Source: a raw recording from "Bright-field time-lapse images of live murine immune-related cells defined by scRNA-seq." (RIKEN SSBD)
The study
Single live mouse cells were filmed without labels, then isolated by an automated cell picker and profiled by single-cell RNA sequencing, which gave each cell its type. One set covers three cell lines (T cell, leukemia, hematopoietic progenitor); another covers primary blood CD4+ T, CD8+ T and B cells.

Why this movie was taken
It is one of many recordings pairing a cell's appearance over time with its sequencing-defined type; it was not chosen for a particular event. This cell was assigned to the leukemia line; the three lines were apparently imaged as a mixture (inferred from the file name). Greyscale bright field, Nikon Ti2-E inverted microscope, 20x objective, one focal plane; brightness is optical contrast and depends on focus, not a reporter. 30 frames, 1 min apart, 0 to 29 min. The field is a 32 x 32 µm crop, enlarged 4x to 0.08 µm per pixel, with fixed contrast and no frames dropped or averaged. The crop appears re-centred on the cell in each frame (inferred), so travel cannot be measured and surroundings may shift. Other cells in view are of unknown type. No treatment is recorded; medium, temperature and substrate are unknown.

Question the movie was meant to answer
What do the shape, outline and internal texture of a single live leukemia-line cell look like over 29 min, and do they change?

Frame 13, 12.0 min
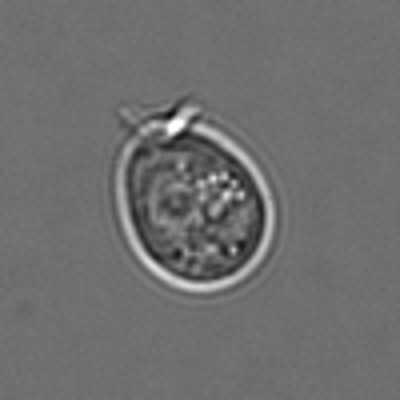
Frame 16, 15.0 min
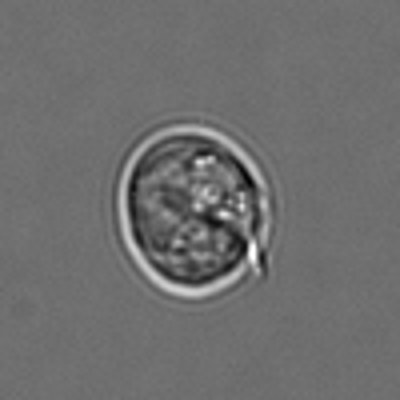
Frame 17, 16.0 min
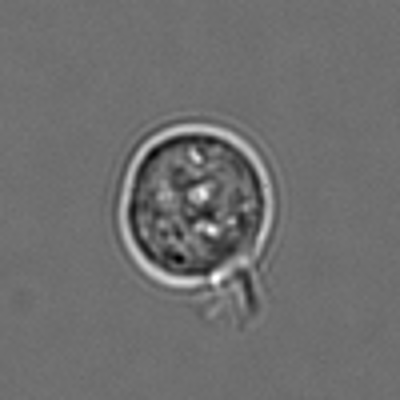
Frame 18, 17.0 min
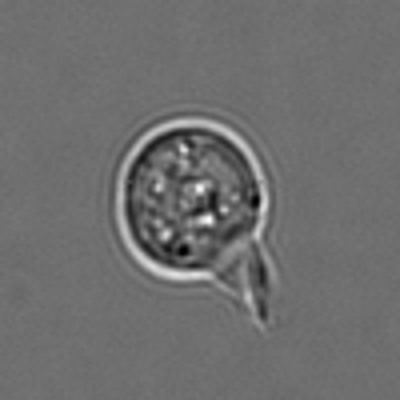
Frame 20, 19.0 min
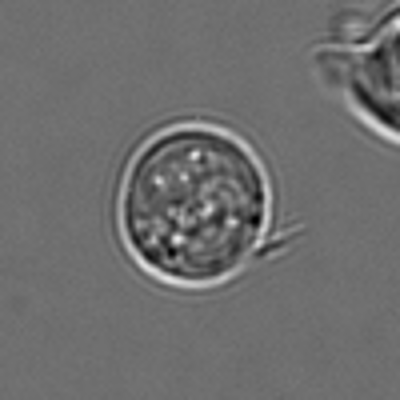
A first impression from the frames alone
One membrane fold swings around the cortex, reverses, and swings back. The cell has essentially one protrusive site at a time, and the site's position changes in a largely ordered way. It starts at the old front pole (12 min), moves over the granule-bearing flank (13-14 min) and reaches the far side by 15-18 min, roughly half a turn. It then returns (19, 20, 21 min), hovers near the old pole (22-25 min) and continues past it (26-27 min). Independent random sites would be expected to jump about more. Dark material at the cell's lower side keeps roughly its bearing through most of this, so the cortical activity appears to move relative to the interior rather than with a rolling cell. Circulating blebs or lamellae ('circus movements') and lateral actin waves are known in other rounded cells. A back-and-forth version in this leukemia line is an inference; at one frame per minute, separate folds forming in turn remain possible.

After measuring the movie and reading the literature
Cell's single protrusion shifts sideways around its edge
In one film, a round mouse leukemia cell that seems to stay in place makes one main protrusion at a time, whose position shifts nearly half a turn clockwise and then back, but pictures one minute apart cannot show whether this is one travelling fold or a chain of new ones.

What cannot be tested comes first. Whether this is one fold or several needs imaging every few seconds; the film has one frame a minute, one focal plane and no membrane label. What follows is one excursion in one cell, absent from three other leukemia-line movies.

From about 12 minutes the cell rounds up and probably stays in place, since a faint background spot is steady from 10 to 25 minutes. It has one main thin, ruffled protrusion at a time. Its bearing goes from 112° at 12 minutes to about 300° at 16 to 18, nearly half a turn clockwise, then back through 338° and 42° to 102° at 21 minutes; it slips back to 68° and drifts to 160° by 27. At 13 minutes nothing breaks the outline, though a bright fold seems to lie over the body. Re-centring of the crop cannot create this change of bearing, and no frames were averaged.

Sites are not independent from minute to minute (shuffle p=8e-5). Persistence of direction is not shown: random signs give as few reversals with p=0.17 and as large an excursion with p=0.55.

The interior does not follow the fold between 12 and 15 minutes: texture shifts by about 10° or less while the fold moves about 146°. Of 42 unrelated frame pairs none matched as well near zero, and an added 60° turn was recovered. Against this, 14 to 15 minutes does not register, and 12 to 16 fits best at -36°, so some turning by 16 minutes is possible. The return leg cannot be registered.

A neighbour arrives at 19 minutes, as the site turns back, and passes the same way round. Bearings correlate (r=0.86), but a random walk does nearly as well (p=0.08), and an earlier close neighbour was not followed.

I favour, at about 50%, new or reshaped protrusions arising near the last site. The nearest paper opened describes such ordered placement in Dictyostelium; a memory model exists, and HL-60 cells make lamellar pseudopods tied to turning. But Dictyostelium rates predict 76° steps, against 31° here; only about one hop a minute fits, and then such a swing with such small steps comes up in 2-5% of runs. That keeps a coherent travelling fold alive at about 25%. A progenitor cell's single bleb also wanders, without the full excursion. The source record does not mention protrusions, and its paper was not found. What is new is one unlabelled example; the mechanism is untested.

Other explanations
1) One coherent fold or actin wave travelling round the cortex and reversing, about 25%. For: consecutive steps under 80°, bright fold over the body at 13-15 min, interior held on most of the outward leg, hopping model only a weak fit. Against: run direction no better than random signs, one event only, 0 of 3 other leukemia movies, 1-min sampling.
2) The return is biased by the passing neighbour, about 13%; it cannot explain the outward leg. For: neighbour appears at the reversal; bearings over 20-27 min correlate, r=0.86, shuffle p=0.006, mean offset -18°. Against: eight points from two drifting series, some read by hand, step correlation 0.35, random-walk p=0.08; at 7 min a closer neighbour near 85° was not followed, the site staying near 140°.
3) The cell body turns or rolls with the fold, about 7%. Against: checks up to 15 min. For: -24° and -36° best fits involving 16 min. Untested at 18-22 min, though weak best fits for 18->21 (-30, -46, -24°) are opposite to the fold.
4) Imaging artefact, about 1-2%. Frames are not repeated, the spot is steady and nothing was averaged; re-centring changes position, not the protrusion's bearing on the body. One focal plane and 1-min sampling can however make separate or out-of-plane folds look like one.
The remainder is undecided mixtures.

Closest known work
Nearest, opened: PMC2668753, Dictyostelium pseudopods extended in order, splits at about 55° from the last and de novo ones in near-random directions. Same: new sites placed near old ones. Differs: moving amoebae, alternating right/left, faster; its rates do not reproduce our step sizes.
PMC3310873 (opened passages): excitable cortex with memory of recent sites and global inhibition; same logic, Dictyostelium and model.
PMC5614560 (opened passages): HL-60 cells make lamellar pseudopods and rosettes linked to turning. Similar structures; a half-turn out and back in a round, stationary cell is not in the passages read.
PMC7380942 (opened passages): Rac/Rho waves in migrating MDA-MB-231 cells, not around a round cell in the passages read.
PMC9337749 (opened, keyword search only): bleb review, no match for circus, rotat or circumferen.
PMC5762918 (not opened; abstract): fast travelling cortical waves in immune cells.
Circus movements are recalled, not read: three searches returned no dedicated paper.
Left as new: only one unlabelled example of a nearly half-turn shift and return in this leukemia line.

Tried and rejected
Thresholded edge intensity for bearing fails when the protrusion is absent or touches a neighbour; the angular-gradient version is better but poor at 13-14 and 26-29 min, so curated readings were used. On the static leukemia cell it finds no temporal order (46° vs 45°, p=0.54), a negative control. In polarised or many-protrusion cells one bearing is a poor summary, so those p values were not used (T-cell line p=0.10, irregular leukemia cell p=0.25, polarised leukemia cell p=0.02). Whole-frame 13->14 match (r=0.54) may include the bright fold, so fold-free sectors replaced it. Rotating a single frame was too easy a control; adding a turn to the real next frame and a null from unrelated frames replaced it. Dictyostelium-rate hopping was simulated and rejected as a quantitative match. Neighbour steering was tested and left unproved.

